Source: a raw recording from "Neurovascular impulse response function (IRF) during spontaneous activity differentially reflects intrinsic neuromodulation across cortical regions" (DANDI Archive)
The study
The authors image the dorsal cortex of awake, head-fixed mice by wide-field microscopy during spontaneous activity, recording neuronal calcium, a neuromodulator (norepinephrine or acetylcholine) and hemoglobin together, with pupil size, whisking and body movement.

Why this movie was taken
It is one of many resting recordings, collected to relate neuronal activity to blood signals across arousal states; it was not chosen for its content. Female Thy1-jRGECO1a mouse with the acetylcholine sensor, no stimulus. Four panels show the same hemisphere (front up, midline at right), brighter meaning more: calcium (jRGECO1a dF/F, -6.3 to +5.4%), acetylcholine (GRAB-ACh dF/F, -2.4 to +1.9%), total hemoglobin (-1.8 to +3.0 uM; blood volume) and deoxyhemoglobin (-4.8 to +2.0 uM). Clip 0 to 37.2 s, 187 frames about 0.2 s apart, each averaging two; processed change from baseline, smoothed, masked black outside the brain. Single cells are not resolved; spatial scale not recorded. Vessel outlines or dimming in panels 1-2 can be artefacts. Behaviour, not visible here: pupil about 0.31 of eye diameter until 7.5 s, about 0.24 until 18 s, then larger, maximum 0.40 at 27-28.5 s, 0.30 at the end; whisking low, slightly higher at 16.5-21 s and 25.5-27 s.

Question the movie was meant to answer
How do calcium, acetylcholine and hemoglobin signals vary over time and across cortical regions, and does their relation depend on arousal?

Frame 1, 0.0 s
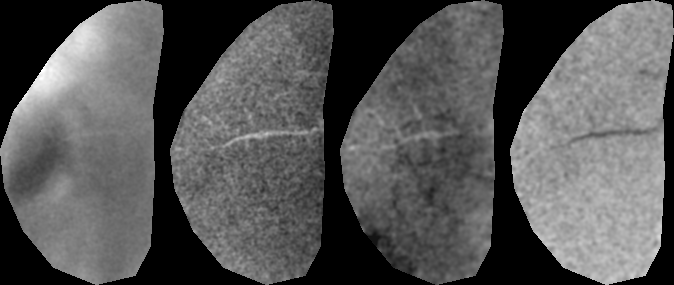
The dorsal cortex of an awake mouse is active without any stimulus. Thy1-driven jRGECO1a reports calcium in excitatory, mostly pyramidal neurons, pooled over many cells and their processes. GRAB-ACh reports acetylcholine, which reaches cortex mainly from basal forebrain axons and, in other work, rises with arousal. Neurons and astrocytes signal to arterioles, which dilate about a second or more after activity. Inflowing blood then normally raises total hemoglobin and washes out deoxyhemoglobin. Acetylcholine may also act on vessels, so the recording asks whether blood follows local neurons alone or also brain state.

At the start the pupil is intermediate and whisking low, suggesting quiet wakefulness. Neurons are regionally divided: calcium is high along the anterolateral margin, probably frontal motor and orofacial cortex, and below baseline in a lateral patch behind it, probably somatosensory cortex, while medial and posterior areas sit slightly below baseline. Acetylcholine is slightly low and nearly uniform, with at most a faint counterpart to the calcium pattern. Blood volume is near baseline, slightly higher laterally, and deoxyhemoglobin is a little below baseline. Along one large transverse vessel, total hemoglobin is above and deoxyhemoglobin below its own baseline; as changes from baseline, these cannot show how oxygenated its blood is. Its trace in the acetylcholine panel is probably a hemoglobin absorption residue, not transmitter release.

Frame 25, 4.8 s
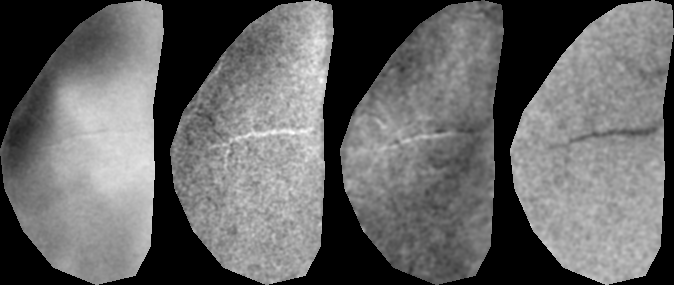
Cortical neurons pass through brief regional episodes, most lasting under half a second, rather than holding the pattern seen at the start. The anterolateral margin fires repeatedly (0.6, 1.0, 1.6, 2.0 s). Posterolateral, probably whisker somatosensory, cortex bursts at 3.2 s with a midline strip, and at 4.2 s a stronger burst spans frontal, anterolateral and lateral cortex. By 4.8 s medial cortex is broadly active while the lateral margin is below baseline, perhaps reflecting alternation between sensory-motor and midline networks.

Blood volume changes more slowly. It rises laterally from 1.6 s to a peak near 2.6 s after the repeated anterolateral firing, partly subsides, then rises again in lateral and whisker cortex at 4.2-4.6 s, about a second after the 3.2 s burst. That fits delayed arteriolar dilation. Deoxyhemoglobin instead swings almost equally everywhere, high at 1.4 and 4.0 s and low at 3.0 s, suggesting a vascular influence shared by the hemisphere.

Acetylcholine stays low until 4.6 s, then steps up within one frame across most of the hemisphere, strongest medially, without a matching pupil change. A basal forebrain pulse is possible, but the rise copies the medial calcium pattern while deoxyhemoglobin is falling, so locally coupled release, crosstalk or absorption could contribute.

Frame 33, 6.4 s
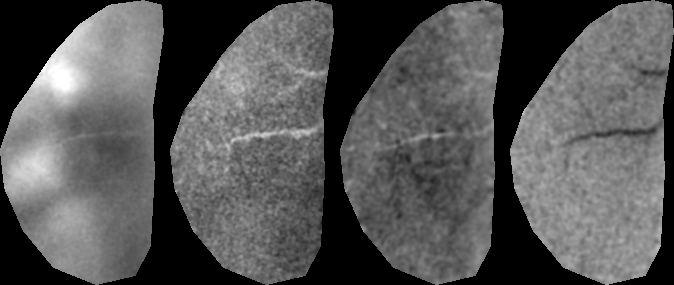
Excitatory neurons switch from medial to lateral activity, while vessels answer earlier firing. The medial calcium episode fades by about 5.2 s, and central sensorimotor cortex dips well below baseline at 5.8 and 6.2 s, with a brief lateral-margin burst between the dips, perhaps through inhibition or a synchronized pause in firing. At 6.4 s, two lateral foci rise abruptly: one anterolateral, probably orofacial sensorimotor cortex, and one posterolateral, probably whisker cortex, with a weaker posterior patch. Their near-simultaneous onset suggests shared input or direct corticocortical links.

Blood volume climbs over lateral, central and anterior cortex, including branching surface vessels, peaks near 5.4 s and then falls. This is about 1.2 s after the frontolateral burst of 4.2 s, its probable cause, whereas medial cortex fills only weakly after its own 4.8 s activity. Deoxyhemoglobin falls across the whole hemisphere to a low at 5.8-6.0 s, about half a second after volume peaks, and deepest in two vessels reaching the midline, consistent with washout into draining veins.

Acetylcholine recedes unevenly, ending lowest posteriorly, without a reported pupil change; its vessel-shaped traces still look like absorption residue.

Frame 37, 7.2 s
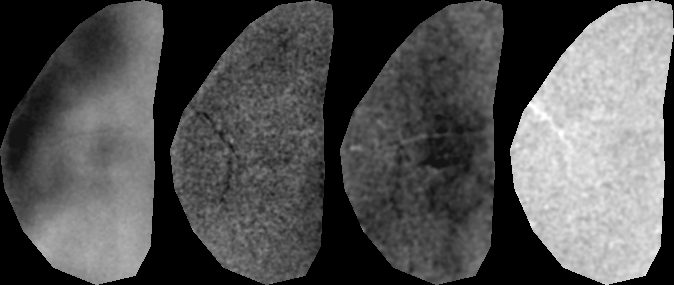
Excitatory activity sweeps away from the lateral cortex within about half a second, like a travelling wave. The anterolateral focus weakens by 6.6 s; activity beside whisker cortex narrows to an oblique strip just medial to it at 6.8 s, then broadens toward the midline by 7.0 s. Lateral neurons fall well below baseline behind it, forming a continuous margin trough by 7.2 s, perhaps through recruited inhibition or loss of shared excitatory drive.

Blood volume falls, most in centromedial cortex, about a second after neurons there went quiet and even as their calcium recovers. Deoxyhemoglobin rises almost uniformly and the midline vessels lose their dip, consistent with less inflow while tissue still extracts oxygen; the uniformity suggests a shared vascular influence.

Acetylcholine, after a brief rise at 6.6 s, drops across the hemisphere shortly before the reported pupil constriction. Falling arousal could contribute, but deoxyhemoglobin climbs by about 1.7 uM over the same 0.6 s and a lateral vessel appears oppositely in the two maps, so absorption may account for much of the drop.

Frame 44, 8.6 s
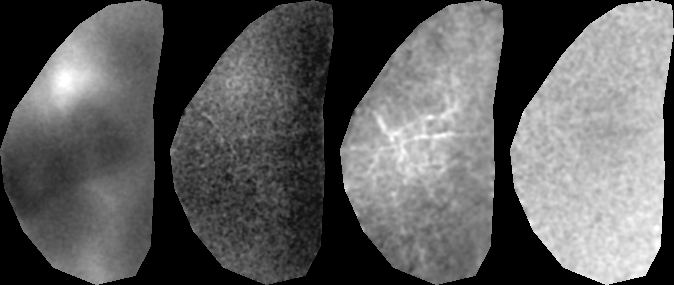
Excitatory neurons alternate between activity and silence at intervals of about a second or less, without a fixed rhythm. The lateral margin fires at 7.4 s. At 7.8 s a strong burst fills central, medial and whisker cortex, the largest event here. Activity then contracts to an oblique band behind a silent margin at 8.0 s and moves to posterior cortex by 8.2 s, like a travelling wave, though separate bursts in succession would look similar at this frame rate. By 8.6 s a strong anterolateral focus, probably orofacial sensorimotor cortex, leaves the somatosensory cortex behind it depressed. Such synchronized activity is known from quiet waking (PMC6476345) and fits the pupil's constriction after 7.5 s.

Blood volume recovers from 7.8 s and fills a branching central and lateral vessel tree by 8.6 s, while the neurons beneath are quiet. The filling territory matches the 7.8 s burst, so arterioles probably dilate in answer to it 0.6-0.8 s later; the first rise, at the burst itself, needs an earlier or shared cause. The brightest trunk runs along the transverse vein, so not all of the tree need be arteriolar. Deoxyhemoglobin peaks near 8.0 s and then falls almost uniformly, consistent with washout.

Acetylcholine is lowest medially, deepest as deoxyhemoglobin peaks, so absorption may contribute. It also weakly echoes the shifting calcium pattern, perhaps through locally coupled release or optical crosstalk.

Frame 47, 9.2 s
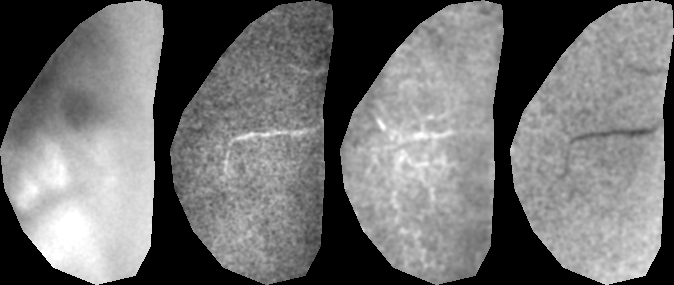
Excitatory activity passes from front to back within about 0.4 s. While the anterolateral focus persists at 8.8 s, neurons in an oblique central-to-lateral band fall to their deepest trough. By 9.0 s central cortex rebounds first. By 9.2 s two patches in probable whisker cortex and a very strong posterior focus, probably visual cortex, are active, while anterolateral neurons drop below baseline. This sequence fits synchronized silence followed by rebound firing, as in low-arousal slow waves.

Arterioles probably keep dilating in response to earlier firing: the central blood-volume tree peaks near 8.8 s, and finer posterior branches fill by 9.0 s, too early to answer the new posterior burst. Deoxyhemoglobin falls broadly, most in a curved vessel reaching the midline and a smaller anterior one, probably veins receiving better-oxygenated blood.

Acetylcholine rises across the hemisphere at 9.2 s, alongside the widespread calcium rise, although the pupil stays small. That could be a brief cholinergic pulse or crosstalk; the vein's mirror-image trace remains an absorption residue.

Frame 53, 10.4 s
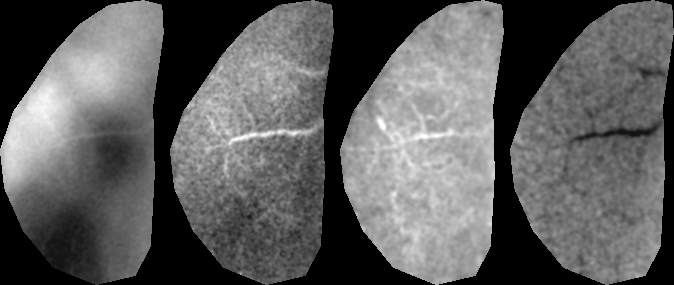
Excitatory neurons continue the low-arousal cycle: the posterior, probably visual, burst collapses within 0.2 s while lateral cortex falls into a trough. Calcium then evens out across the hemisphere by 9.8 s. At 10.0 s the posterior cells that burst are themselves deeply silent, a burst-then-pause sequence probably driven by recruited inhibition or potassium currents. Frontal and lateral neurons start rising as this pause begins. By 10.4 s lateral sensorimotor cortex is strongly active, opposing silent medial and posterior patches.

Blood volume peaks across the whole hemisphere at 10.0 s, with posterior arteriolar branches filling further, then eases slightly. The posterior part, 0.8 s after the 9.2 s burst, may include an early answer to it, but filling began before it and extends well beyond it, so earlier firing or a shared influence must contribute. Deoxyhemoglobin falls broadly, fastest from 10.0 s and deepest in the two midline-reaching vessels, consistent with washout reaching the veins.

Acetylcholine flickers hemisphere-wide from frame to frame, in step with small changes in blood volume, so this flicker is probably hemodynamic. Beneath it, the posteromedial signal stays raised at 9.6 s, where calcium also remains relatively highest, then dims over the posterior calcium trough and brightens laterally. That match supports crosstalk or locally coupled release.

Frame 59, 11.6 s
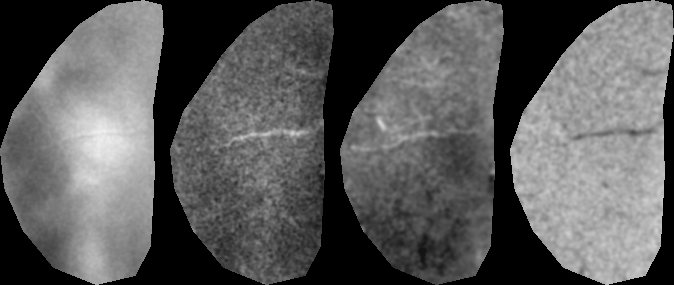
Excitatory neurons keep cycling, with lateral and centromedial cortex active in turn. Lateral firing collapses into a trough by 10.8 s while the silent medial patch recovers, becoming part of an oblique active band at 11.0 s. Probable whisker cortex bursts at 11.2 s and quiets within 0.2 s. Activity then appears along the midline and in a small patch medial to the burst, and by 11.6 s in a strong centromedial focus, probably limb-trunk sensorimotor cortex.

Blood volume falls most posteriorly and in a medial patch just behind the transverse vessel. Both sites had deep calcium troughs about a second earlier, suggesting that arterioles lose tone-relaxing signals locally when neurons pause. Deoxyhemoglobin rises almost uniformly from its low near 10.6 s and the veins lose much of their dip, consistent with less inflow. These hemisphere-wide swings have so far recurred every three to five seconds, perhaps vasomotion, which occupies 0.05-0.25 Hz in awake mice (PMC12361817).

Acetylcholine stays relatively high anterolaterally at 10.8 s, where calcium also remains above the silent lateral margin and posterior cortex, and brightens slightly laterally with the 11.2 s burst. Its map keeps copying calcium, compatible with crosstalk or locally coupled release.

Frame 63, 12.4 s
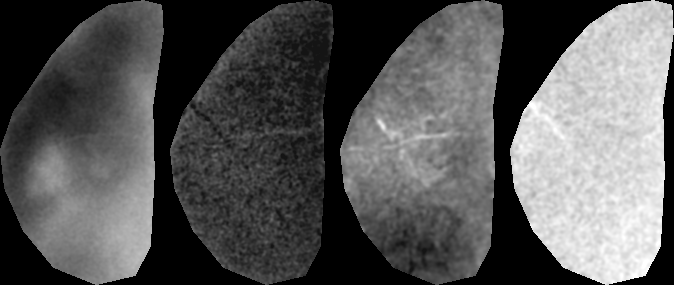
Excitatory activity weakens in the centromedial focus by 11.8 s, as a strong burst ignites along the lateral margin, probably face or secondary somatosensory cortex. The burst lasts until 12.0 s and collapses by 12.2 s, while the anterolateral neurons in front of it fall into a deep trough. Silence then spreads along the lateral margin and across frontal cortex, leaving a smaller focus in probable whisker cortex and moderate posterior activity, which suggests the slow cycle continues while the pupil stays small.

By 12.4 s blood volume refills a central vessel tree, including branches behind the transverse vessel, about 0.8 s after the centromedial burst, fitting an early arteriolar response. Deoxyhemoglobin still rises almost everywhere, so renewed inflow has not yet washed it out; an oblique lateral vessel stands out, probably a vein carrying blood from which more oxygen was extracted.

Acetylcholine flickers by up to 0.8% dF/F between frames and is lowest hemisphere-wide at 12.4 s, most frontomedially. Steps this abrupt are probably too fast for the sensor, and calcium is also low then, so the drop need not be transmitter. Its vessel traces mirror deoxyhemoglobin, marking absorption residue.

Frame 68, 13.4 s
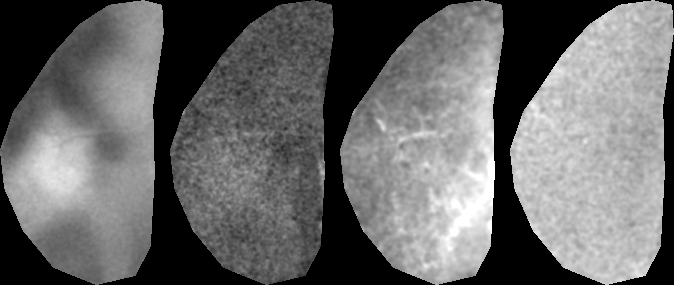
Excitatory neurons repeat the burst-then-pause cycle. Posterior, probably visual, and posteromedial cortex burst at 12.6 s with a smaller centromedial focus. Activity spans central and medial cortex at 13.0 s as the outer posterior cortex drops out, and posterior neurons are deeply silent at 13.2 s. Frontolateral neurons recover by 12.8 s as the trough moves back into lateral cortex. Probable whisker cortex then starts rising at its lateral edge at 13.2 s and bursts strongly by 13.4 s, beside a silent medial patch, consistent with rebound firing after the pause.

Posterior blood volume recovers from 12.8 s, and a branching posteromedial vessel tree fills steeply from 13.0 s. Its territory closely matches the 12.6 s burst, 0.6-0.8 s earlier, so arterioles probably dilate in answer to it; filling is strongest near the midline, where calcium stayed raised longest. Deoxyhemoglobin falls everywhere, most posteromedially, consistent with washout where inflow is greatest.

Acetylcholine alternates hemisphere-wide every 0.2 s, probably too fast for sensor kinetics. Its local match to the 12.6 and 13.4 s bursts favours crosstalk or locally coupled release.

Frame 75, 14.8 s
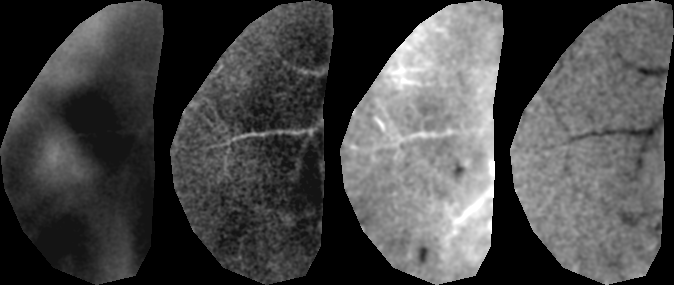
Excitatory neurons now hold one local active state while the rest of cortex keeps cycling. The whisker-cortex burst collapses into a deep trough by 13.6-13.8 s as an anterolateral focus, probably orofacial sensorimotor cortex, ignites. That focus stays active until 14.6 s, longer than most earlier bursts, joined at 14.2 s by a brief burst along the lateral margin behind it. By 14.8 s it has faded and nearly the whole hemisphere is silent, the deepest pause so far, sparing a whisker-cortex patch.

Blood volume reaches its highest level so far at 13.8-14.2 s, raised everywhere and most posteromedially, over a second after the posterior burst. It then recedes there, leaving an oblique vessel, probably an artery, since it lacks a deoxyhemoglobin trace of its own. Anterolateral surface vessels fill by 14.2-14.8 s, about a second after the focus began, a good local match for activity-driven arteriolar dilation. Deoxyhemoglobin falls broadly, earliest posteromedially, and ends deepest in the transverse and anterior vessels, probably veins receiving better-oxygenated blood.

The acetylcholine signal rises over the anterolateral focus without visible lag, again compatible with crosstalk or local release; its sharp vessel traces mirror deoxyhemoglobin.

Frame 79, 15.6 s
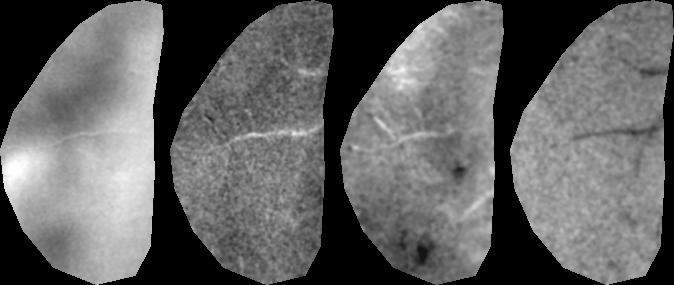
Excitatory neurons in probable orofacial sensorimotor cortex fire again rather than ending their active state: the anterolateral focus that faded at 14.8 s returns at 15.0 s, falls silent at 15.2 s and returns smaller at 15.4 s. Three alternating frames cannot establish a rhythm, and faster changes would be undersampled here. Medial neurons recover from their deep pause by 15.2 s, pause again with posterior cortex at 15.4 s, and at 15.6 s burst strongly together with the posterior part of the lateral margin, probably secondary somatosensory cortex, while the anterolateral-to-central band quiets.

Anterolateral vessels stay filled, matching the repeated firing there. Posterior and medial blood volume falls, most in a posterior patch whose neurons were deeply silent at 14.8 s, supporting a local, delayed loss of dilation. Deoxyhemoglobin rises broadly and the veins' dips shrink, consistent with reduced inflow.

The acetylcholine signal brightens with the anterolateral focus at 15.0 and 15.4 s but only faintly with the stronger lateral and medial burst at 15.6 s, so a fixed amount of crosstalk may not be the whole explanation.

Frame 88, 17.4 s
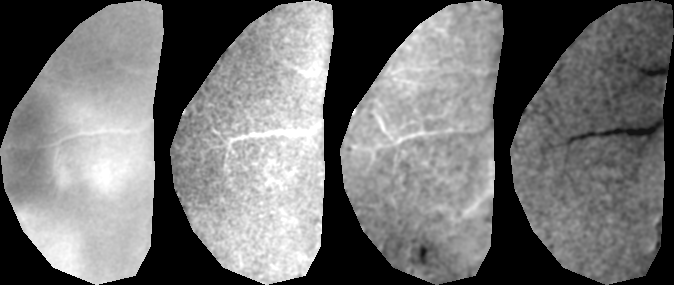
Cortex appears to enter a brief activation, probably an early step in arousal. Until 16.8 s excitatory neurons keep cycling: the lateral burst moves forward along the margin, peaks at 16.0 s, and gives way to near-global low calcium at 16.4 s. It reignites strongly at 16.8 s ahead of a silent oblique band. By 17.2 s lateral neurons fall silent while calcium rises elsewhere, and by 17.4 s centromedial and posterolateral foci are active.

Acetylcholine steps up hemisphere-wide at 17.0 s, while calcium is still low, and climbs further by 17.4 s, strongest medially where calcium then peaks. This coincides with slightly higher whisking and precedes the reported pupil dilation, fitting basal forebrain release; its start before the calcium rise argues against crosstalk alone. Deoxyhemoglobin drops sharply and almost everywhere over the same frames, deepest in the midline-reaching veins, so absorption may inflate the rise.

Blood volume climbs across nearly the whole hemisphere to a peak at 16.6-17.0 s, sparing a posterior patch, and then begins to ease. Calcium was low in most regions during the climb, so a shared vascular influence probably adds to local coupling. The deoxyhemoglobin drop that follows is consistent with delayed washout.

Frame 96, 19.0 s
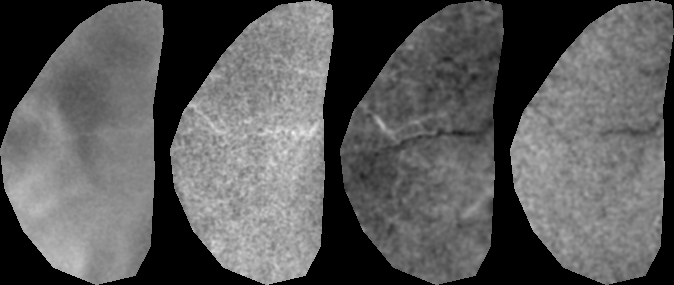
The cortex holds an arousal-like state as the pupil begins to dilate: excitatory neurons stay active together instead of bursting and pausing. From 17.4 to 18.8 s calcium remains above baseline over most of the hemisphere, highest in centromedial and posterior cortex, and changes from frame to frame only about half as much as before. A frontal-to-central trough at 19.0 s ends this steady state.

Acetylcholine is high throughout, with a medially strongest maximum at 18.2 s, and falls by 19.0 s. In other work basal forebrain and whisking-related cholinergic axon activity rises together (PMC10238096), and such input desynchronizes cortex, so a cholinergic pulse is likely. However, the maximum coincides with the lowest deoxyhemoglobin and the map resembles calcium, so absorption and crosstalk probably enlarge it; the dip at 18.0 s and jump at 18.2 s are too abrupt to be transmitter alone.

Blood volume falls throughout, despite the sustained firing, lowest laterally and frontomedially, while centromedial and posterior branches are relatively spared where calcium is highest. Deoxyhemoglobin bottoms at 18.0-18.2 s, deepest frontomedially, then recovers. Local coupling therefore seems to ride on a shared loss, perhaps noradrenergic constriction, known in arousal. Paired bright and dark edges along the transverse vessel suggest slight brain displacement, so its apparent loss of hemoglobin may not be vascular.

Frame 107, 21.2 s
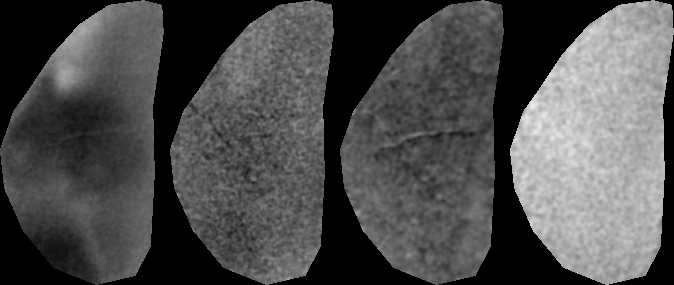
Strong burst-and-pause cycling returns as the acetylcholine episode ends. Apart from a frontolateral trough at 19.4-19.6 s, excitatory calcium stays fairly even until 20.0 s, while acetylcholine remains high, mainly medially and posteriorly, where calcium is also higher. Acetylcholine falls by 20.4 s. Probable whisker and secondary somatosensory cortex then burst strongly at 20.8 s, and by 21.2 s central and posterior neurons are deeply silent beside an anterolateral focus. In other work acetylcholine suppresses slow synchronized activity, so its loss may permit this, although the pupil remains larger. Acetylcholine's final low partly copies the calcium trough, so crosstalk may deepen it.

Blood volume bottoms near 19.4 s, especially frontomedially, recovers to baseline by 20.0-20.4 s, most posteriorly, and falls again by 21.0 s, too soon after the lateral burst to show an answer to it. Deoxyhemoglobin dips slightly near 20.4 s and then rises almost uniformly by 21.2 s, consistent with oxygen extraction outpacing reduced inflow.

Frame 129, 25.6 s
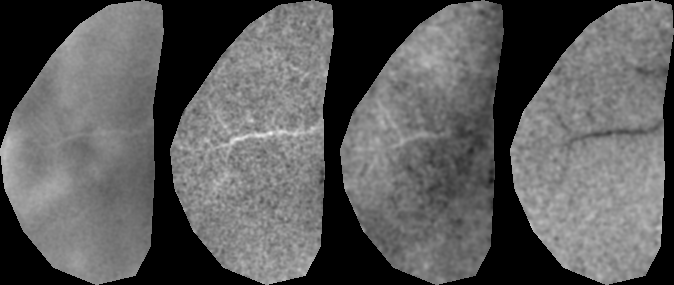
The cortex moves out of large burst-and-pause swings toward more even activity, probably as arousal builds before the pupil maximum. At 22.0 s excitatory neurons in lateral, probably whisker, cortex are deeply silent behind an active frontolateral rim, and at 22.2-22.4 s a posterior patch follows. Most later pauses are shallower. A posterolateral burst at 24.2 s passes forward and back along the lateral margin by 24.6 s and fades by 24.8 s without a comparable trough, and by 25.6 s calcium is nearly even.

Acetylcholine climbs from a hemisphere-wide low at 22.0 s to a higher level by 25.6 s, as whisking slightly increases. Basal forebrain input may be desynchronizing cortex, although deoxyhemoglobin falls over the same period, so absorption could inflate the rise and certainly fits the mirrored vessel traces.

Blood volume rises anterolaterally by 22.6-23.4 s, about a second after firing there, fitting arteriolar dilation. Deoxyhemoglobin then stays low and falls further from 25.2 s, deepest in midline-reaching veins, consistent with washout. Posteromedial volume instead declines, where calcium has on average been lowest (about -1.8% against -0.1% frontally). Volume thus splits along the same lines as neuronal activity, though constriction or movement near the midline may add to it.

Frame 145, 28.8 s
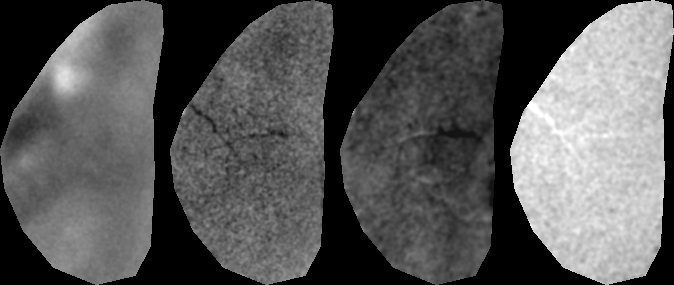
The cortex passes through an arousal peak in which vessels lose blood despite widespread neuronal activity. From 26.2 to 27.4 s excitatory neurons hold a second steady active state, calcium raised across most of cortex except a lateral patch at first, with the smallest frame-to-frame changes seen so far. Acetylcholine reaches a medially strongest high at 26.2-26.6 s just before the pupil maximum and stays raised until 27.6 s, fitting a basal forebrain pulse. By 27.2 s it has eased slightly although deoxyhemoglobin is lower than at 26.6 s and the anterolateral neurons burst strongly, so neither absorption nor crosstalk alone explains it.

Blood volume then falls almost everywhere, lowest at 28.2 s, one to two seconds after activity that should have dilated arterioles, and most where calcium had been high at 27.2 s. A shared constriction, perhaps noradrenergic, may override local coupling, though movement may exaggerate the loss along the midline and transverse vessel. Deoxyhemoglobin climbs steeply by 28.8 s, most in the oblique lateral vein, consistent with extraction outpacing inflow, and may deepen acetylcholine's final low.

The steady state ends in a broad calcium trough at 27.8 s. A strong lateral burst at 28.0 s, deep lateral and frontal troughs at 28.4-28.6 s and renewed anterolateral firing at 28.8 s show burst-and-pause cycling near the pupil maximum.

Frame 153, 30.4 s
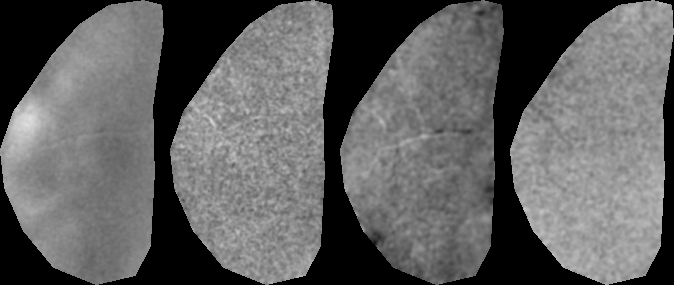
Blood flow probably rebounds as the arousal peak passes, while excitatory neurons keep cycling. Blood volume recovers first in lateral cortex, from about 29.0 s, and fills anterolateral surface vessels by 30.4 s, but stays lower medially. The lateral lead follows bursts there by about a second, fitting arteriolar dilation. Deoxyhemoglobin peaks near 29.2 s, then falls steeply and broadly. The oblique lateral vein turns from above to below its surroundings, consistent with fresher blood reaching it after inflow resumes. Relaxing constriction, together with repeated lateral firing, could explain this order.

Lateral calcium alternates between troughs and activity, with a strong lateral-margin burst at 29.2 s between lows at 29.0 and 29.6-29.8 s; at 29.6 s an anterolateral focus returns ahead of a silent band. By 30.4 s one lateral focus remains amid fairly even activity.

Acetylcholine bottoms near 29.4-29.6 s, then rises, along the whole midline and posteriorly by 29.8-30.0 s and hemisphere-wide by 30.4 s. Falling deoxyhemoglobin probably inflates this, as the vein's reversed trace shows, but its uniformity does not explain the medial lead. Posteromedial calcium was also raised then, but frontomedial calcium was not, so a cholinergic pulse is plausible beside crosstalk.

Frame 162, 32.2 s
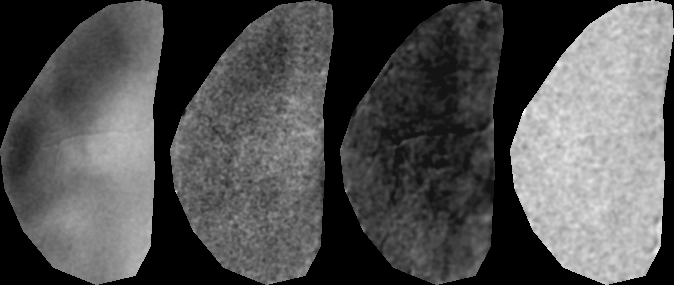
The cortex loses blood volume again, ending the vascular rebound after only about a second. Deoxyhemoglobin reaches a broad low at 30.8-31.2 s, deepest in the transverse and anterior midline-reaching vessels, consistent with fresher blood reaching veins. Blood volume then falls from 31.4 s, lowest centrally and frontomedially by 32.2 s, while deoxyhemoglobin rises steeply and uniformly, suggesting that extraction outpaces falling inflow. Posterior and lateral cortex are relatively spared.

Excitatory neurons keep cycling: a lateral burst at 31.0 s weakens and shifts backward at 31.2 s, and central and frontal silence deepens through 31.4-31.6 s, before centromedial cortex is strongly active by 32.0 s. The silence and the volume loss occupy similar territory, so lost local drive probably contributes, but volume starts falling too early for this to be the whole cause.

The acetylcholine signal falls overall by 32.2 s but stays higher centromedially and lowest frontally, copying calcium; absorption plus crosstalk may explain much of this.

A second volume loss, after the pupil maximum, weakens noradrenergic constriction tied to that peak as the sole explanation; slow vasomotion, which in awake mice spans 0.05-0.25 Hz (PMC12361817), or systemic pressure changes may contribute.

